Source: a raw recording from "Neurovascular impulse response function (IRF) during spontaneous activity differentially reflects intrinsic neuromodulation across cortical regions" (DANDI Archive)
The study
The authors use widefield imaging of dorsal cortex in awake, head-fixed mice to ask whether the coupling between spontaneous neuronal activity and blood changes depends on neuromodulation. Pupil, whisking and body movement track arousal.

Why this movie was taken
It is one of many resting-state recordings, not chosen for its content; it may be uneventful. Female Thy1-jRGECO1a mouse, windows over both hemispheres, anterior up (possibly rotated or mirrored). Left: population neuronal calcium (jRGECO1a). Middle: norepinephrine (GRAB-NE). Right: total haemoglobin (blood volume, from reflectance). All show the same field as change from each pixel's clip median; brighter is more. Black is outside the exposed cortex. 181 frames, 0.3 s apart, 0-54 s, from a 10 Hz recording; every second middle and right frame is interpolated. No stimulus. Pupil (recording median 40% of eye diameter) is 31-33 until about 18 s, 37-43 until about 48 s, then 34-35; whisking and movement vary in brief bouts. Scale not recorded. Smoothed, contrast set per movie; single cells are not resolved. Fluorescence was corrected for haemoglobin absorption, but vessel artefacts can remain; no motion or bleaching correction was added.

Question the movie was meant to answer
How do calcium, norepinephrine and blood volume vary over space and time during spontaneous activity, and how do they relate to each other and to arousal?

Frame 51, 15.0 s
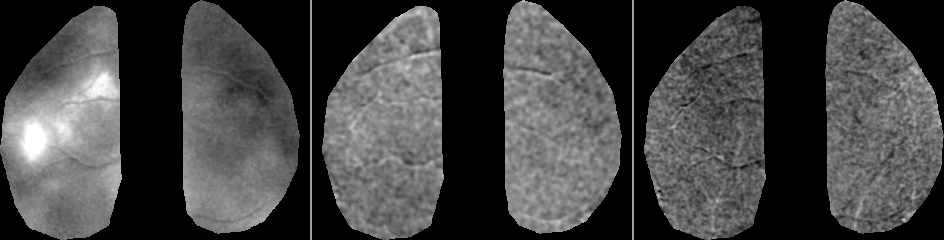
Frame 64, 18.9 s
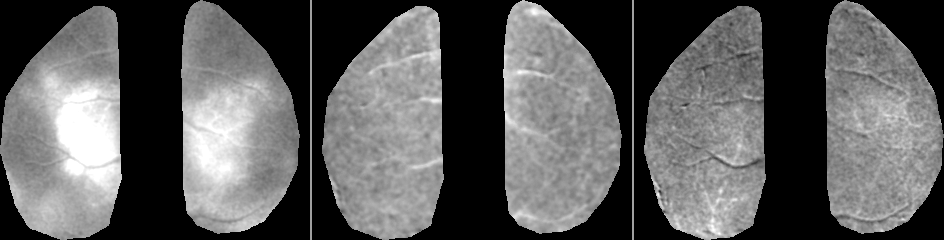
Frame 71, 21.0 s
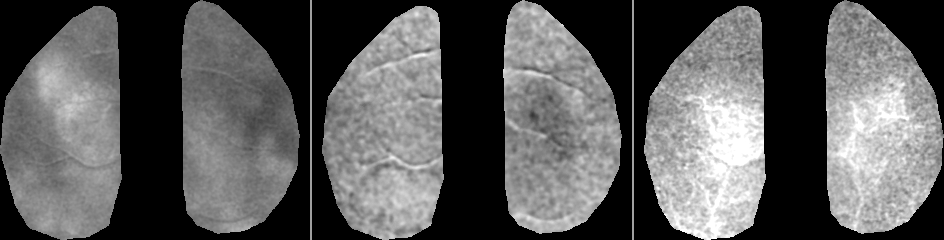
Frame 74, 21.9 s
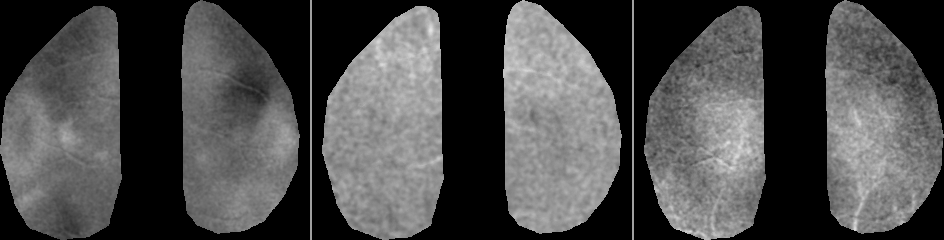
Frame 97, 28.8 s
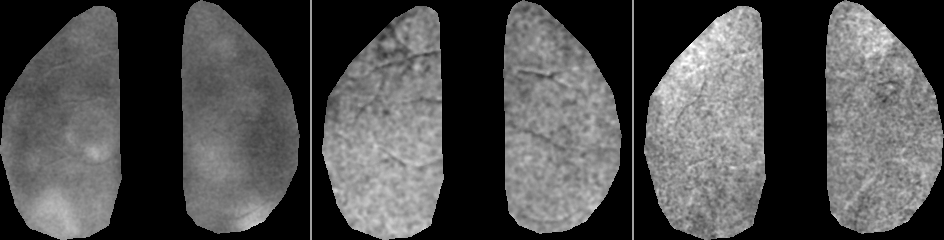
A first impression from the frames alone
A lateral-anteromedial pair of foci recurs at least three times, including a third firing at 49.2 s. Seen: the lateral focus and a separate anteromedial focus are both bright at 15.0 s, and a related pattern with a diagonal band appears at 47.1 s. At 49.2 s both 15.0 s sites light again, more weakly, beside a small anterolateral focus; the notes call these only scattered foci. The opposite hemisphere has no equal pair. At 44.7 s the lateral site is active alone while almost everything else is low. Established: whisker sensory and motor areas are reciprocally connected. Inference: one site may ignite a linked network or fail to, so the pair could show gating of long-range transfer within one hemisphere. The reported whisking average around the first two events does not support a simple whisking trigger.

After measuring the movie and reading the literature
Whisker-touch and frontal cortex spots brighten together
In resting mice, a spot in the side cortex (probably whisker touch) and a spot near the front midline (probably whisker movement) brighten together more often than chance in most of the hemispheres tested, which matches a long-known link between these areas; whether one drives the other was not testable.

What could not be tested comes first. The cause of the pairing needs fast, side-specific whisker video or silencing of one site; neither exists here. The clip has one frame per 0.3 s and whisking as 2 s means, so direction, gating and a whisker trigger are all open. An event test with a crude baseline was not significant.

The spots themselves are real. At 15.0 s and 49.2 s a lateral and an anteromedial spot in the left hemisphere rise together at the same places, 4.4 and 5.1 SD, then 4.0 and 2.7 SD. The third claimed event, 47.1 s, has its lateral peak about 20 pixels away, so 2 of the 3 events are the same pair. A weaker pair at 14.4 s was missed.

Measured against the local surround, the frontal spot was active at 6 of 10 lateral events, against 1.6 expected, and this held for five ways of defining the surround. Four of 10 lateral events had little frontal response. Coupling remained after the named events were removed.

It is not special to one hemisphere or clip. With sites chosen on one half of each clip and tested on the other, joint events exceeded chance in both halves in 6 of 8 hemispheres, from three mice; one hemisphere each of Thy1_332 and Thy1_335 failed. At fixed scaled positions only 4 of 8 showed it, and a one-hemisphere movie gave no significant joint events. Two discrete islands are clear only in Thy1_288. No claim is made beyond these animals.

From position these are probably barrel cortex and whisker motor cortex. The nearest paper opened, PMC4909937, shows barrel seeds with islands in motor cortex; PMC5328594 shows barrel spikes accompanied by barrel and motor signal. Nothing of principle is left as new.

Could processing have made it? Median subtraction per pixel and smoothing of at most 1.5 px cannot link spots about 90 px apart. Global brightness could, but local contrast and control pairs reject that. Taking every third frame hides delays under 0.3 s and may merge sequential events into 'simultaneous' ones. A 54 s excerpt gives few events: the 5 joint frames fall in two episodes. Haemoglobin tracked calcium above chance at the frontal spot but not at the lateral one.

The gating reading is not shown: frontal responses form a spread, and the frontal spot also fires alone. The source paper was not readable; its record does not mention the pairing. This is a known network seen event by event.

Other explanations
1. Gated transfer (lateral event ignites or fails to ignite AM), about 5%. For: 4 of 10 lateral events have AM below 1 SD. Against: AM values at the 10 events run 0.5, 0.7, 0.8, 0.9, 1.4, 1.9, 2.3, 2.7, 2.8, 5.1 SD with no obvious gap low down; too few to test bimodality. No delay at 0.3 s, so no direction. AM also fires without the lateral site (32.1 s: AM 3.7, lateral 0.4).
2. Common drive from thalamus, arousal or small whisker movements: a possible cause of the same network, about as likely as direct cortical coupling. Needs fast, side-specific whisker traces; only 2 s means exist here, so it cannot be run and is neither supported nor excluded.
3. Broad co-activation of sensorimotor cortex sampled at two points rather than two discrete foci: about 10% for Thy1_288, where local contrast and separate seed-map islands argue against it; likely in part for Thy1_332.
4. Motion, vessels, display scaling, repeated frames: under 5%. Vessel-scale signal at the named frames is ordinary (0.34-0.44, median 0.39), and control pairs show no coupling.
5. Chance: under 3% for the coupling; single weak events could still be chance.

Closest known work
Nearest: PMC4909937 (opened). GCaMP6 imaging; barrel seeds show expected long-distance connectivity to motor areas, with same-side 'islands of remote co-activation' in motor cortex. Same: the two-island map. Differs: green indicator, home-cage head-fixation with water reward, correlation maps rather than single events. Left as new: only that it can be seen as single events in these clips; no new principle.
PMC5328594 (opened): spikes of barrel neurons accompany calcium signal in barrel and motor cortex of both hemispheres during spontaneous activity. Differs: spike-triggered averages.
PMC6284571 (opened): resting connectivity carried by transient coactivations of strongly connected areas. Differs: this pair not discussed in the passages read.
PMC10860602 (opened): silencing whisker-motor axons did not alter barrel activity in spontaneous whisking; a caution against assuming motor-to-barrel drive.
PMC5798595 (opened): frontal whisker motor area strongly innervated by barrel cortex; optogenetic.
Ferezou 2007, Mohajerani 2013, Vanni and Murphy 2014 are cited there; not opened.

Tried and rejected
- Hemisphere-median baseline: event test not significant. Local contrast was adopted after that result; five ring sizes and the split-half test then agreed.
- Fixed scaled positions: 4 of 8 hemispheres; right-side sites in a check were chosen after seeing maps, so the split-half test was added.
- First split-half run let surrounds of some site pairs overlap, which can inflate r; repeated with sites at least 66 px apart, which is the run cited.
- My earlier statements that 36.6 s was a lateral-only event and that haemoglobin generally supports the lateral events are withdrawn.
- Lateral peak position or size did not predict AM (rho 0.01, 0.14; 47 mixed peaks).
- Delay of either site: zero-lag peak; no direction claimed.
- Crossed left-right pairs: r 0.23 and 0.14, no excess joint events.
- GRAB-NE at the sites: weak zero-lag r 0.19-0.22, not tested against chance.

